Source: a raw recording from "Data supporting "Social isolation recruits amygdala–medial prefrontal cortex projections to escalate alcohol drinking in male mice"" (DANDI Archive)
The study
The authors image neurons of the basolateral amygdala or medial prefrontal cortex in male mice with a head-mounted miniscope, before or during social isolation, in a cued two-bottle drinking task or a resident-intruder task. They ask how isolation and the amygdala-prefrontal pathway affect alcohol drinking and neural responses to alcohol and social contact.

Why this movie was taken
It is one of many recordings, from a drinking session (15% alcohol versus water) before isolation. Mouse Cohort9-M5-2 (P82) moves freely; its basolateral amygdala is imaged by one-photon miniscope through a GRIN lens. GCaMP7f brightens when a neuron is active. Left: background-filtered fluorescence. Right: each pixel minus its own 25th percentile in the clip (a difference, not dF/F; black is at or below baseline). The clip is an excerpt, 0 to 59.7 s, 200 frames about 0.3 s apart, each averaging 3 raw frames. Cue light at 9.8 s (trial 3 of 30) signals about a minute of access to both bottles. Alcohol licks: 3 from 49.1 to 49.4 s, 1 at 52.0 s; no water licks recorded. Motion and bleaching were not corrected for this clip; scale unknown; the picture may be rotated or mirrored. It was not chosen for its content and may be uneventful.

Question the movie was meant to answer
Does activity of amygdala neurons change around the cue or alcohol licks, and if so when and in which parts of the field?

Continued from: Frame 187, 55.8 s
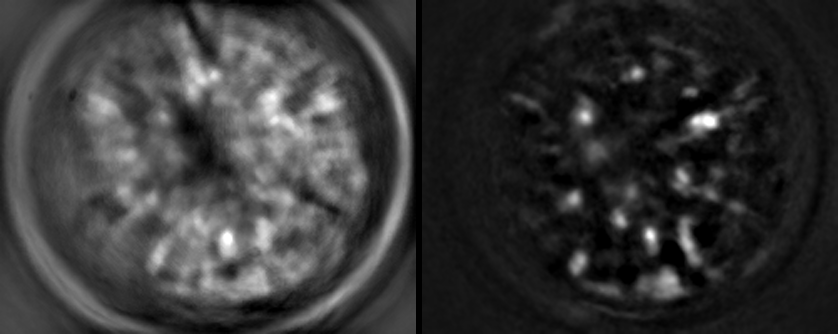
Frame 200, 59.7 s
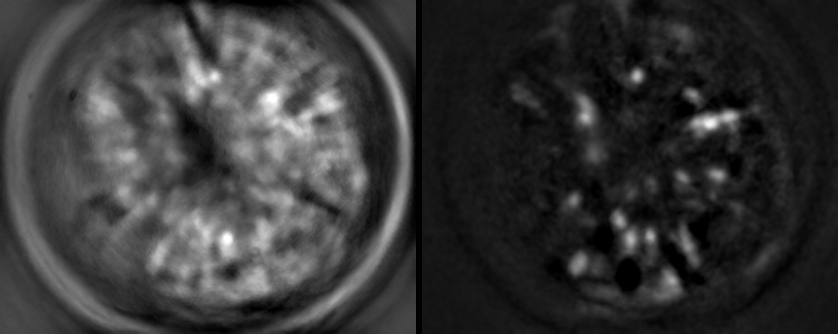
The amygdala hands activity on once more, 4 to 8 s after the last lick. The lower-centre cell peaks near 56.4 s and its left neighbour near 57 s, then both dim over two to three seconds. A round cell at the right climbs from 56.4 s and an upper spot peaks near 57.6 s; both stay compact after the tissue shift at about 57.6 s, so calcium entry is likely. A spot between the lower-centre cells appears by 58.5 s and grows to the end. It lies where the lower cluster was bright at the start, so that neuron or group has probably become active again, although a dark patch enlarging below it leaves some displacement possible. The upper-right pair dims and gains a streak-like extension, partly motion, while the upper-left cell persists.

Over the clip, small groups of neurons take turns being active before the cue, soon after it, during the wait and after drinking, and many sites are used more than once. Neither the cue nor the licks recruits the field as a whole. The upper-right pair's new member is the strongest lick-timed candidate, but it began before contact; the left cell that rose about a second after the first licks is another. One trial cannot separate approach, taste and chance.

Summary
Amygdala principal neurons combine sensory and value-related inputs, and local inhibition is known to keep their firing sparse. Here, small scattered groups take turns being active against a mostly quiet field, typically rising within one to three seconds and fading over several. A few cells rise by 3.6 s and about six more sites near 5 to 6 s, before the cue. About ten sites, mostly left and lower, brighten in turn 0.5 to 3 s after it. One lower-centre cell then leads at 13.8 to 17.7 s and another from about 19.5 s. Brighter staggered recruitment follows at 24 to 27 s and again at 35 to 39 s. Around the licks, a second upper-right cell joins one already bright, and a left cell rises about a second after the first licks; another scattered set, partly reused, rises from about 54 s. The brain slides slightly beneath an almost still lens, probably with head movement, adding streaks and paired bright and dark bands. Several rises survive when frames from the same tissue position are compared, including the right-of-centre bar and the lower-right band.

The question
Partly. Activity changes after the cue and around the licks, but neither link is established. A left cell begins to brighten by 10.2 s, before the tissue shift, and about ten sites, mainly left and lower, gain by about 13 s, against one or two just before the cue. However, a smaller group rose near 5 to 6 s without a cue, and the same analysis in three other mice shows no burst of onsets within two seconds of theirs. Around the licks, the second upper-right cell strengthens from about 47.7 to 51 s, beginning before contact. The left cell rises from 50.4 s and peaks near 52.2 s, so it follows the first licks but begins before the lick at 52.0 s. Lower-left, lower-edge and lower-right sites also gain. Approach, taste, movement and chance remain alternatives. The field as a whole never responds.

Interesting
1. Many sites are reused. The right-of-centre site is bright at 6 to 11 and 27 s, the left-of-centre site at 3 and 35 s, the lower cluster at the start and end, and one left cell after both the cue and the first licks. These neurons may be more excitable or share recurring input. Confidence is moderate, since overlapping cells could blur together. Test with motion correction, source extraction and tracking across all 30 trials.

2. Staggered group activity occurs near 5 to 6, 10 to 13, 24 to 27 and 35 to 39 s. It could reflect shared input during changes in movement, arousal or approach, and the group after the cue could be a slow cue response. Confidence is low to moderate. Compare coactivity with shuffled traces, align it to the cue on every trial, and add behavioural video and pupil or breathing measurements.

3. Signals commonly take about three to seven seconds to fall by half, and about four to five in other mice of this study, against about 0.3 s for GCaMP7f responses in mouse visual cortex (PMC10060165). This could be sustained firing that bridges the wait before drinking, or slow calcium and indicator clearance shared by most cells. Confidence is high for prolonged signals but low for either cause. Deconvolve corrected traces, subtract neuropil, compare drinking and non-drinking trials, and calibrate against electrophysiology.

